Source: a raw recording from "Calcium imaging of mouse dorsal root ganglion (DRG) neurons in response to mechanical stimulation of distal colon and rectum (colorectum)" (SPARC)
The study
The authors characterise how sensory neurons supplying the distal colon and rectum respond to mechanical and chemical stimuli, and where they lie in thoracolumbar and lumbosacral DRGs. Colorectum, spinal nerves and DRGs are kept connected ex vivo in 32–34°C Krebs solution.

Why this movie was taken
It is one of many recordings made across ganglia, mice and stimuli, not chosen for its content. It shows the T12 DRG of a female mouse, 18.5 weeks, zymosan group (not explained in the record). VGLUT2 sensory neurons express GCaMP6f (brighter when calcium rises); widefield. The stimulus, inferred from the file name, is probably graded colorectal distension (15 to 60 mmHg); onset times are not recorded. Only a small share of a ganglion's neurons serve the colon. Top: fluorescence as deposited, reduced in size. Bottom: same field, aligned, showing each spot's rise over baseline relative to its surroundings (black none, white 4%), lightly smoothed; it hides field-wide changes, and movement, focus shifts or debris can light it up. Rings or crescents there are probably dust. 175 frames, 0 to 34.8 s, one kept in 12, so brief events can be missed. Scale not recorded.

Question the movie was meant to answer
Do any cells in this ganglion change their calcium signal during the recording, and if so where and when?

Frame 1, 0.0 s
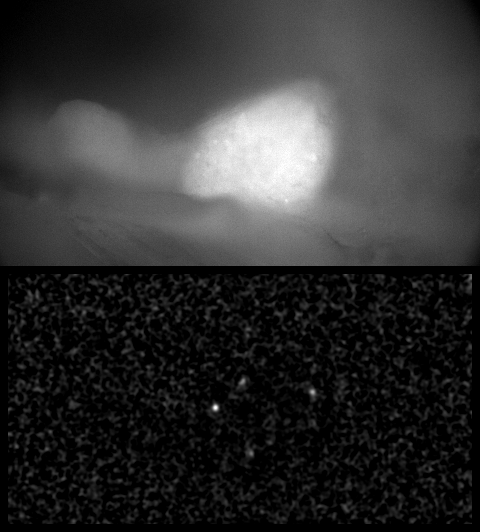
The bright tissue is the T12 dorsal root ganglion, a packed cluster of sensory cell bodies whose VGLUT2-expressing neurons carry GCaMP6f. The dimmer lobe beside it is probably nerve or root tissue, or an out-of-focus part of the preparation. Each neuron sends one axon branch to the periphery and another to the spinal cord. When the gut wall stretches, mechanically gated channels in colonic endings depolarise the terminal, and spikes travel to the ganglion. Spikes that invade the soma open voltage-gated calcium channels, so GCaMP6f brightens quickly, then fades over roughly a second or more as calcium is cleared and the sensor unbinds. The recording probably tests which of the few colon-supplying neurons respond to graded distension.

The ganglion's strong overall glow is mostly resting GCaMP fluorescence summed through its depth, and most of its neurons show no local rise. Four spots within it already stand above baseline: a compact, strongest one toward the end facing the paler lobe, a weaker one near the opposite margin, and two faint ones between them, toward opposite edges. These may be neurons with ongoing firing or raised calcium, but bleaching or a focus shift could also leave early frames above baseline. One frame cannot link them to distension.

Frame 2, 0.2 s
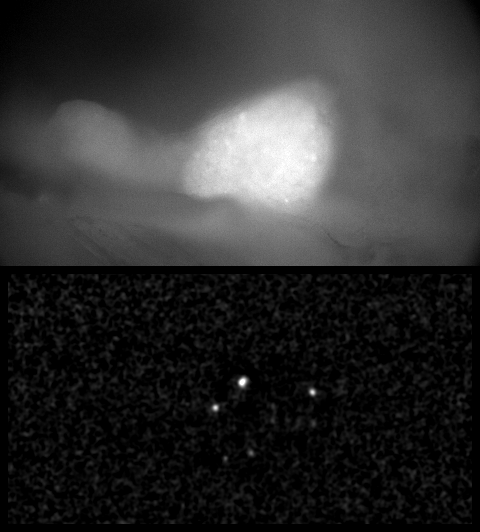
One sensory neuron near the ganglion's edge, on the side toward the paler lobe, has taken up calcium sharply. It was one of the two faint spots at the start and is now the strongest, and a bright soma-sized point also stands out there in the raw fluorescence, about 8% above its surroundings. A rise this steep within 0.2 s fits a spike or short burst invading the soma and opening voltage-gated calcium channels, with GCaMP6f following within tens of milliseconds.

The neuron near the opposite margin rises in the same interval, though less, so two well-separated cells gain calcium almost together. The neighbour nearest the paler lobe instead dims but remains above baseline, as expected if calcium were being cleared after earlier firing. Because these cells change in different directions, shared bleaching or a focus shift is now a weaker explanation. Two or three very faint spots are too close to noise to call. Whether distension or spontaneous firing drove the rises is unknown.

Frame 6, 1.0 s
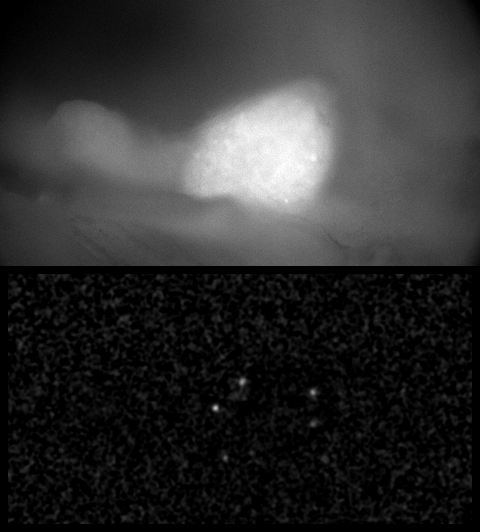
The neuron that fired near the edge is now clearing its calcium. In the raw fluorescence its signal peaks at 0.4 s, has lost over a quarter of its rise by 0.6 s and is under a third of its peak by 1.0 s, when it is dimmer than its neighbour nearest the paler lobe. That time course fits a spike or short burst that has stopped, with pumps, exchangers and mitochondria removing calcium while GCaMP6f releases it. The faint diffuse patch beside this soma may be a deeper, out-of-focus neuron, or movement.

The opposite-margin neuron follows a similar course on top of a raised level: it peaks at 0.4 s too and loses about half of its signal by 1.0 s. Shared input could explain two cells firing together once, and so could coincidence. The neighbour nearest the paler lobe declines more slowly, by about a third since the start, suggesting slow clearance or sparse firing, and one spot along the lower edge fades faster. A fainter lower-edge spot and one beside the opposite-margin neuron stay in place, so they now look like more than noise. Nothing here yet points to distension.

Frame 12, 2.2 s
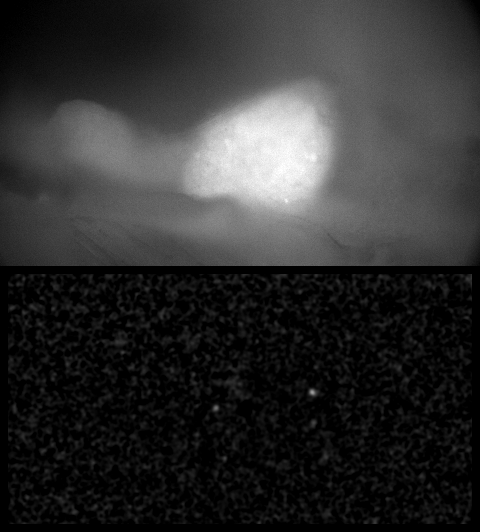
The neuron that fired near the edge has finished its calcium transient: its compact signal falls away by about 1.6 s, with no second rise. The soma therefore returned close to its own baseline within about 1.2 s of its peak, as expected if a brief burst stopped and clearance was left unopposed. In lumbosacral ganglia recorded with the same sensor, somata usually recover within 1–2 s of a spike (PMC6513768). Only the faint diffuse patch beside it lingers, still too vague to call a cell.

The neighbour nearest the paler lobe keeps declining, to well under half of its starting signal, then stays dim but above baseline. Slow clearance or thinning spikes fit this better than steady repeated firing. One lower-edge spot is lost and the other fades almost into the noise.

The opposite-margin neuron instead dips until 1.6 s, then brightens modestly from 1.8 s, becoming the strongest signal. A few added spikes probably renewed its calcium entry. This time the neuron near the edge stays silent, so the two cells do not always act together.

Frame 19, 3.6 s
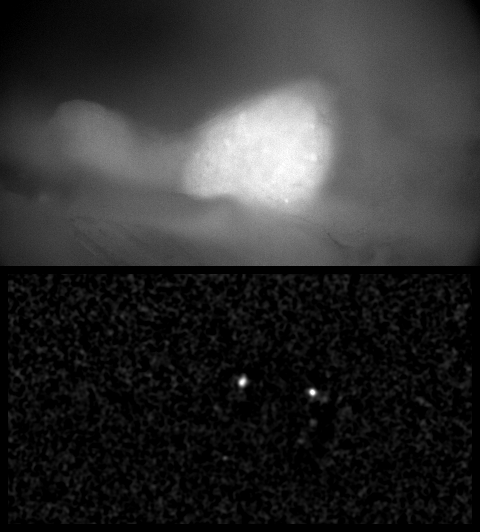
The neuron near the edge on the side toward the paler lobe has probably fired again. After more than a second near baseline, a compact, soma-sized signal returns at its site, barely visible at 3.4 s and among the strongest by 3.6 s. This abrupt rise again suggests a short burst opening voltage-gated calcium channels, and a repeat about 3.4 s after the first points to intermittent firing. The diffuse patch beside it was present beforehand, so an adjacent cell cannot be fully excluded.

The opposite-margin neuron behaves differently: its calcium climbs steadily from 2.2 s to about 3.2 s, then stays high, possibly clipped by the display. Such a ramp fits repeated spikes adding calcium faster than it is cleared. Meanwhile the neuron nearest the paler lobe fades almost to noise, so a common focus shift explains these changes poorly. The two rises start about a second apart, giving no clear shared distension onset.

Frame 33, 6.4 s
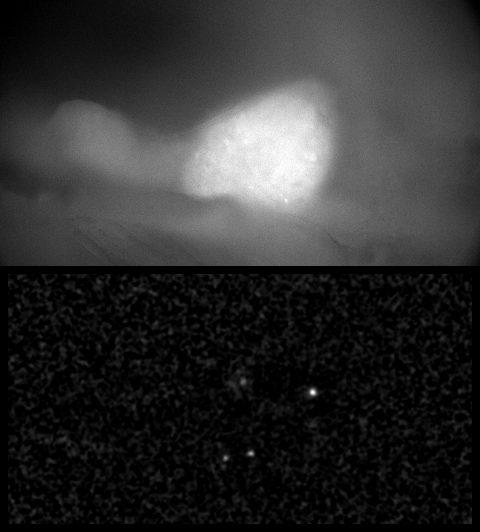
The neuron near the edge has completed a second, larger and longer calcium transient. This confirms the repeat firing that was uncertain at 3.6 s: the soma peaks at about 4.2 s, some 16% above its surroundings in the raw fluorescence and nearly twice the first rise, stays high until about 4.8 s, then falls to a few percent by 6.0 s. More spikes or a longer burst would give both the height and the duration, and clearance takes over once firing stops. The opposite-margin neuron stays high, sinking only slowly, consistent with continued firing replacing most of the calcium removed.

An interior neuron on the same side as the bursting one starts to brighten in the raw fluorescence from about 4 s and keeps its gain, the first rise here that does not decay. A faint cell deeper in the ganglion near the opposite-margin neuron is raised from about 3.8 s and gone by 5.4 s. Two spots along the lower edge then strengthen: one reappears at 5.2–5.4 s where a spot stood at the start, and the other, almost lost at 5.0 s, rebounds by 6.0 s. The neuron nearest the paler lobe does not recover. The close timing could reflect shared input or coincidence, so distension remains unproven.

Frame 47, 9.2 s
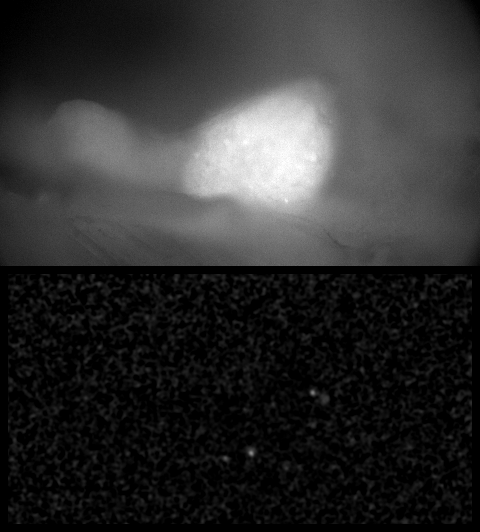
The neuron near the edge has fired a third time, more briefly and weakly than before. Its soma lingers just above baseline until 7.4 s, jumps to about 4% above its surroundings by 7.6–7.8 s, has largely fallen by 8.2 s and is gone by 8.8 s. In lumbosacral ganglia one spike usually gives more than 3% (PMC6513768), so one or a few spikes could suffice here. Its three rises come roughly 3.5 to 4 s apart, hinting at intermittent, perhaps rhythmic firing, although three events are too few to establish a rhythm.

The opposite-margin neuron sinks gradually, pauses near 8.0 s just after that burst, then is clearly dimmer by 9.2 s, so its firing has probably thinned out. A broad, faint spot next to it, separate from the spot seen earlier along the same margin, emerges from about 8.4 s and is probably a blurred soma gaining calcium.

The interior neuron takes a second step up from about 7 s and levels off near 8.4 s, now 4–5% brighter than at the start. The two lower-edge neurons rise and fall again within the interval. These mixed directions still argue against one distension-locked response.

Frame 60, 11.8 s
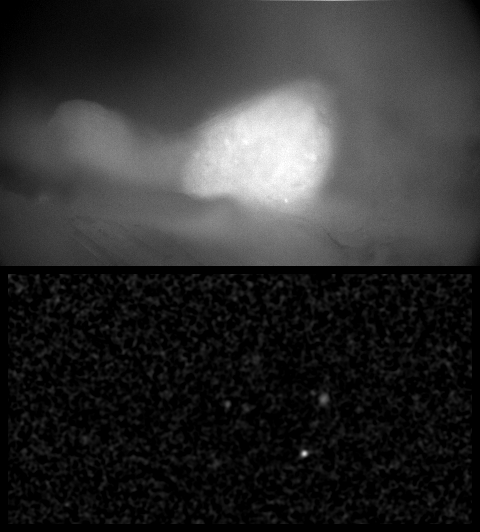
A different sensory neuron has joined in: near the ganglion's lower edge, toward the opposite margin, a soma with no signal at 11.0 s is faint at 11.4 s and the strongest by 11.8 s. That compact, fast rise fits a spike burst driving calcium entry. Before that, the intermittent neuron gives a fourth transient at the same site, as small as its third: up by 10.4 s, largely gone by 11.0 s. The interval is now about 3 s, so the spacing is only loosely regular.

The opposite-margin neuron, otherwise declining, recovers partly at 10.8–11.0 s, just after that burst, then is nearly lost by 11.8 s. Shared input to the two cells is possible, but so few coincidences could be chance. Its broad neighbour strengthens to a plateau, resembling a deeper, blurred soma gaining calcium. The two lower-edge neurons active earlier fade to noise by about 11 s, probably because firing stopped and clearance took over.

The interior neuron holds the level it reached by 8.4 s, without decay, which suggests tonic firing or very slow clearance. A second soma nearer the paler lobe, already bright from the start, begins a faint rise.

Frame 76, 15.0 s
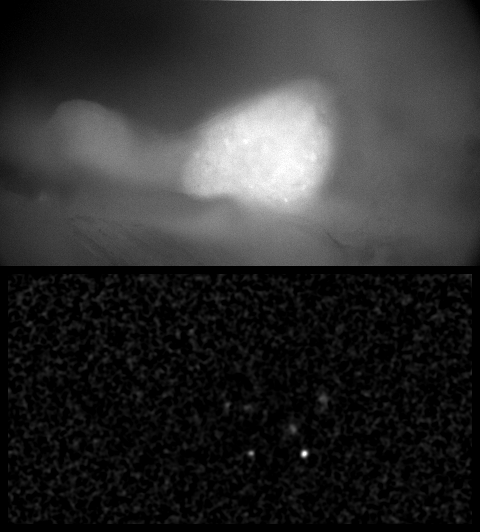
The lower-edge neuron that joined at 11.8 s is now firing in a sustained way. Its soma brightens to about 7% above its surroundings by 13.0 s, then settles about a quarter lower and holds through 15.0 s, so repeated spikes are probably replacing calcium almost as fast as it is removed, after a stronger start.

Two other cells join more slowly. A broad, faint spot deeper in the ganglion, between this neuron and the opposite margin, emerges around 12.8 s and is clearer from 14.0 s, probably a blurred soma gaining calcium. A compact soma along the lower edge, nearer the paler lobe, appears by 13.4 s, dips at 14.0 s and then strengthens. It is the lower-edge neuron that was active from about 5 to 10 s, now resuming low-rate firing.

Meanwhile, the broad spot at the opposite margin fades a little, the compact neuron beside it is silent, and the intermittent neuron shows no further burst, which weakens the idea of a rhythm. The staggered rises could reflect distension recruiting cells at different thresholds or independent firing. The interior neuron stays steadily raised while the soma beside it, nearer the paler lobe, weakens and returns, so one shared movement explains them poorly.

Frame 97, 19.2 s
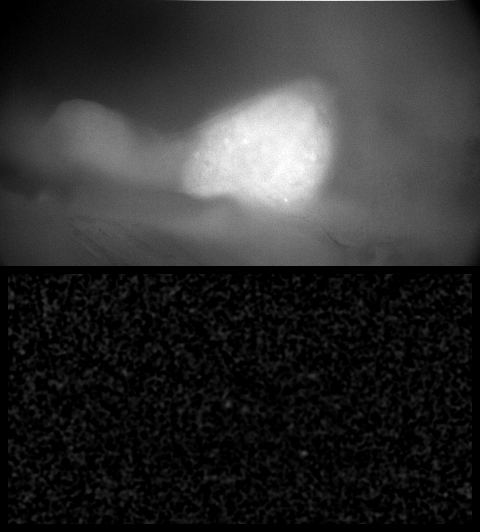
The lower-edge neuron is ending its sustained firing, and most of the active group goes quiet with it. Its soma stays strongly raised until about 16.4 s, then declines from 17.2 s to almost background by 19.2 s. This fall takes over two seconds, slower than the intermittent neuron's roughly one-second recoveries. Spikes probably thinned out gradually, or a larger calcium load took longer to clear.

Its companion along the lower edge shuts down first, nearly gone by 16.4 s, while the broad cell at the opposite margin is lost by 17.2 s and the broad, deeper soma fades by about 18.4 s. Such staggered endings could follow adaptation or falling distension pressure across afferents with different thresholds, but independent firing fits too. Focus drift is an unlikely cause, because the tissue's sharpness and neighbouring somata stay constant.

The interior neuron keeps its raised level as the others fall silent, and the soma next to it, nearer the paler lobe, strengthens faintly from 17.8 s. That contrast shows the quiet is not shared by the whole ganglion.

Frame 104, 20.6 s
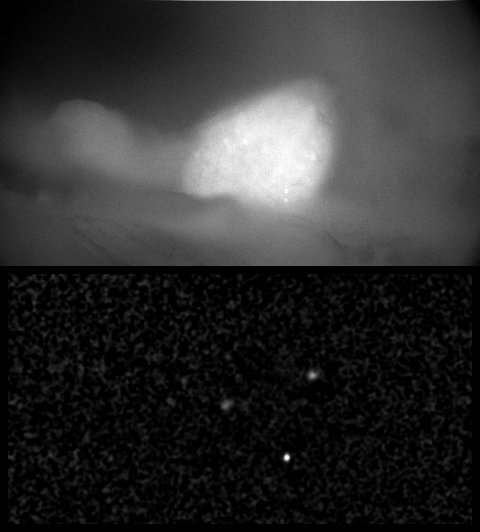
A new group of sensory neurons becomes active as the previous one finishes. The lower-edge neuron that fired from 11.8 s clears its last calcium and is lost by about 20.2 s. A separate soma on the same edge, slightly nearer the paler lobe, then rises from barely visible at 20.2 s to the strongest signal by 20.6 s, and a new point appears in the raw fluorescence beside one that has been bright throughout. This steep, compact rise fits a spike burst opening voltage-gated calcium channels. It lies well away from the lower-edge companion that went quiet by 16.4 s, so it is a newly active cell.

A cell in the upper part of the ganglion, toward the opposite margin, starts earlier, climbing from about 19.0 s to 20.0 s and then holding, as repeated firing would do. The bright soma nearer the paler lobe strengthens until about 20.4 s. The interior neuron next to it holds its earlier level without following, so real calcium entry is likelier there than movement. The onsets, about a second apart, could reflect rising distension or independent firing.

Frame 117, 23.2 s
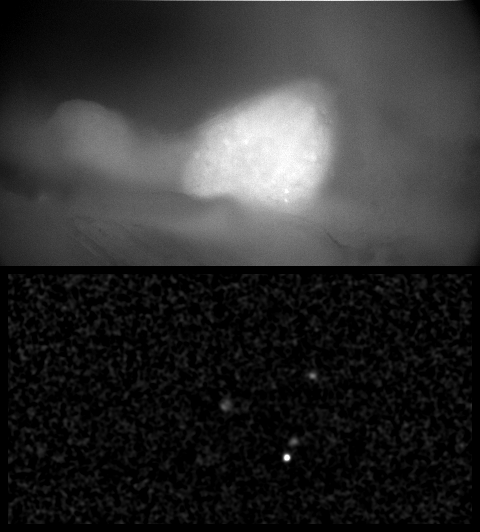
The lower-edge neuron has moved from a burst into sustained firing. Its soma holds its strong signal from 20.6 to 23.2 s, and in the raw fluorescence it stays level at about 6–7% above its surroundings, so repeated spikes are probably replacing calcium as fast as pumps and exchangers remove it. A single burst would have begun to fade by now, as the intermittent neuron's did.

A second cell close by, slightly deeper in the ganglion, starts to gain calcium: it is barely detectable at 22.4 s and clear by 22.8–23.2 s. Its broad, faint outline and slow rise suggest a blurred soma firing at a low rate. Scattered light from its bright neighbour is unlikely to explain it, because that neighbour was equally bright for about two seconds beforehand.

The upper neuron slips by about a fifth by 21.4 s, then holds, so it probably keeps firing at a slightly lower rate, while the bright soma nearer the paler lobe remains steadily raised. Recruitment therefore continues cell by cell, without a common onset pointing to distension.

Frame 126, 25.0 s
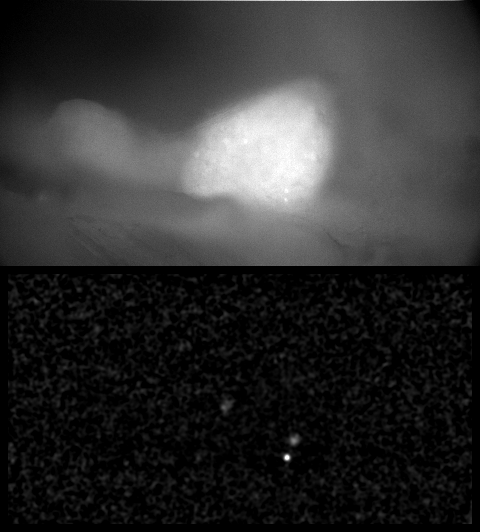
The upper neuron has stopped firing, or nearly so, while the pair at the lower edge stays active. Its soma holds a weak signal to about 23.8 s, dims by 24.0–24.4 s and is lost by 24.8 s. That roughly one-second fall resembles the intermittent neuron's recoveries, and fits clearance of a small calcium load once spikes no longer replenish it.

The lower-edge neuron stays strongly raised, now more than four seconds after its onset, so its firing has probably continued. Its signal looks slightly smaller and softer by 25.0 s, perhaps the first sign of slowing as it drops away from the display limit. Its deeper neighbour instead gains calcium modestly, most clearly from 24.4 s. These opposite trends argue against scattered light linking the two.

The resting-bright soma remains faintly raised with a shifting outline, so slight movement may still contribute. One cell falling silent as another strengthens again shows no single shared response, though afferents adapting at different rates to a held distension could also produce it.

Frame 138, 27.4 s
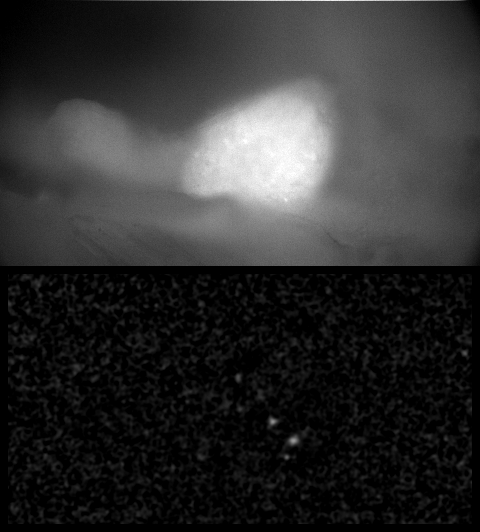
The lower-edge neuron is now ending its sustained firing. Its soma dims steadily from about 25.4 s and is only faintly raised from 26.6 s, while its point in the raw fluorescence weakens too. This supports the slowing suspected at 25.0 s: fewer spikes let removal outpace calcium entry, and the small remainder probably reflects unfinished clearance or sparse firing.

Its deeper neighbour moves the opposite way, gaining calcium gradually to become the strongest signal by 27.0–27.4 s, which now firmly excludes scattered light. A third soma, further into the ganglion and slightly toward the paler lobe, is first detectable at 26.2 s and climbs for over a second. Such a slow ramp fits repeated low-rate spikes summing, rather than one burst, although focus drift could contribute.

The resting-bright soma fades into noise by about 26.6 s, and a faint spot nearer the upper edge stays too weak to interpret. Activity still passes between cells without a shared onset.

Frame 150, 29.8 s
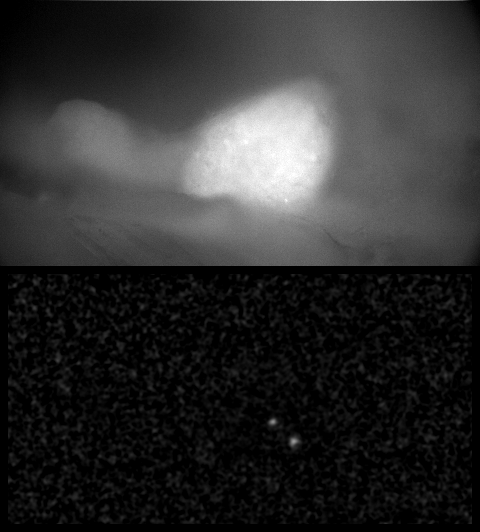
The lower-edge neuron has finished its response, leaving two deeper neurons as the clearest active cells. Its faint remainder is almost lost by about 28.6 s, so pumps and exchangers have probably cleared the last of the calcium after firing stopped. Its own point in the raw fluorescence is gone too; the point still bright close by belongs to a separate soma that has been bright since the start.

The deeper neighbour and the third soma stop climbing and hold nearly steady for over two seconds. Each may have reached a balance in which repeated spikes bring in calcium as fast as it is removed. Slow clearance alone should have shown some decline, and a lasting focus change is unlikely because the rest of the tissue keeps its sharpness.

The weak upper-edge spot disappears by about 28.2 s, and no new cell joins. The interior neuron that brightened early also stays at its raised level. Matching plateaus could reflect afferents firing through a held distension, but their onsets were seconds apart.

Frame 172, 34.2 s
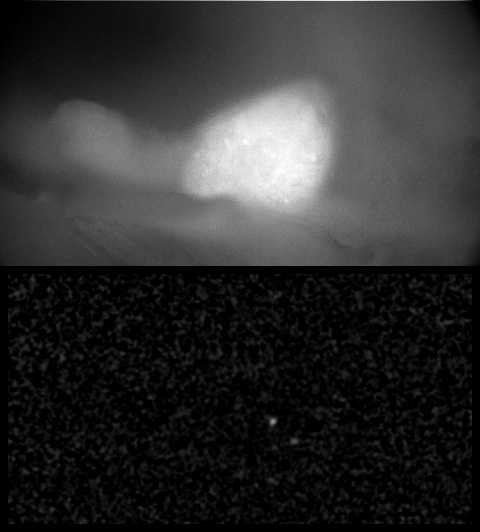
The two deeper neurons are no longer in step: one is slowly losing calcium while the other holds its load. The deeper neighbour of the lower-edge cell fluctuates around a slightly lower level until about 32.0 s, then fades to about half of its peak by 34.2 s. This decline is slower than the intermittent neuron's roughly one-second recoveries, so its spikes probably thinned out gradually instead of stopping at once.

The third soma, further into the ganglion, stays compact and steady and is now the strongest signal. It has been raised for about eight seconds, which fits tonic firing that keeps calcium entry matched to removal. The divergence argues against a shared focus change, although slight drift affecting one cell remains possible.

No other neuron clearly joins. The interior neuron that brightened between about 4 and 8 s is still raised, so sustained calcium now persists in at least two cells and is waning in a third. Afferents adapting at different rates to distension could produce this, as could independent firing.

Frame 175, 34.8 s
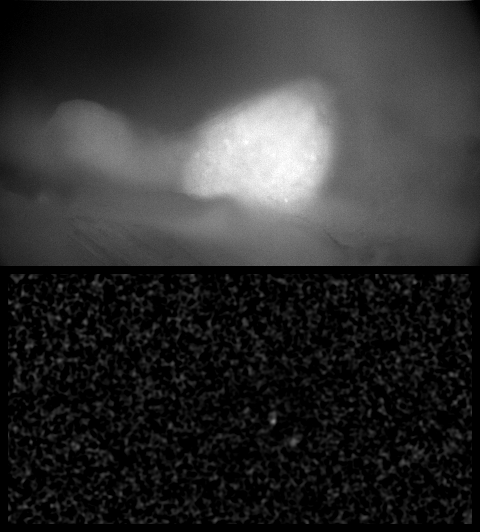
The ganglion ends the recording with the same two deeper neurons still holding calcium above baseline, and no other cell joins. The third soma keeps its compact signal to 34.6 s, more than eight seconds after it appeared, so tonic firing remains the likeliest reading. Its slightly dimmer, split outline at 34.8 s comes as noise rises across the whole field, even outside the tissue, so it does not show that firing slowed. The deeper neighbour stays at about half of its peak, and sparse firing may be sustaining it. The interior neuron also ends as bright as it has been since about 8.4 s.

Over the whole movie, calcium does change in a small set of neurons: in short repeated bursts, in rises lasting several seconds, and in one lasting step that never decays. Most of the ganglion shows no local response. Apart from a few near-coincident rises early on, the onsets are staggered from first to last, which fits either afferents with different distension thresholds or independent firing. Without the pressure record, this movie cannot separate them.

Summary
A small set of sensory neurons in the T12 ganglion takes up calcium, mostly each on its own schedule, while most somata show no local change. Spikes reaching a soma probably open voltage-gated calcium channels; GCaMP6f brightens, then dims as pumps and exchangers clear the calcium.

The neuron near the upper edge, toward the paler lobe, gives four transients at one site: from the start, then from about 3.4, 7.4 and 10.2 s, with peaks of about 9, 16, 4 and 4% over its surroundings. The opposite-margin neuron is raised at the start, climbs again from 1.8 s, sinks slowly from about 4 s and is lost by about 12.5 s; a separate broad cell beside it is raised from 8.4 to 17 s. One lower-edge neuron is raised at the start, from 5.2 to about 11 s and again from 12.8 to about 17 s; a second is raised from 11.4 to about 19.5 s, and a third from 20.2 to 28.6 s. An upper neuron is raised from 19 to 24.8 s. Two deeper neurons, rising from about 22.4 and 26.2 s, remain raised to the end. An interior neuron brightens by 4–5% in the raw fluorescence between about 4 and 8.4 s and never returns; the lower panel largely misses it because its baseline is taken from the raised state.

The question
Yes, some cells change, and where and when is clear for the strongest ones. Frames at 0.0 and 3.6 s show the intermittent and opposite-margin neurons brightening at fixed sites; 15.0 s shows both silent and another lower-edge neuron active; 25.0 s shows the third, beside a soma that is bright throughout. The tissue shifts by less than a pixel and keeps its sharpness, so movement or focus cannot explain these. The faintest spots remain uncertain. The movie cannot say whether distension caused any change. Other recordings of the same field weaken a simple distension reading: the intermittent site bursts irregularly through a mucosal shear recording and is silent in another distension recording, and most of these cells do not repeat their order there.

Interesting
1. The intermittent neuron repeats about every 3–4 s, then falls silent. This could be spontaneous bursting, or an ending driven by gut contractions. I am sure of four events and doubt a strict rhythm, since its firing in the shear recording is irregular. A similar earlier study had nifedipine in its Krebs (PMC6513768), which would damp contractions; whether it was used here is not stated. The opposite-margin neuron rises at nearly the same moment in some bursts, too few to exclude chance. Longer full-rate recordings with pressure logged, with and without nerve block, would help.

2. Some neurons give brief transients, others stay raised for five to eight seconds, and one steps up for good. In that earlier study calcium recovered within 1–2 s and summed above 0.5 Hz, so long rises suggest repeated firing, though slow clearance is possible. The interior soma is still bright early in one shear recording and dims during it, so its raised state is reversible. The soma that is bright throughout is much dimmer in other recordings, so it too may be tonically active here. Recording spikes electrically alongside calcium would test it.

3. Activity passes from cell to cell. This might reflect afferents with different thresholds and adaptation, independent firing, or injury discharge from cut axons. Two lower-edge rises stay above half height for about five seconds, close to the 5 s pressure steps used in that earlier study, but one of those sites also fires at about 20 s in a shear recording. I favour no explanation. Repeated identical distensions with logged onsets, no-stimulus controls and colonic retrograde tracing would separate these.

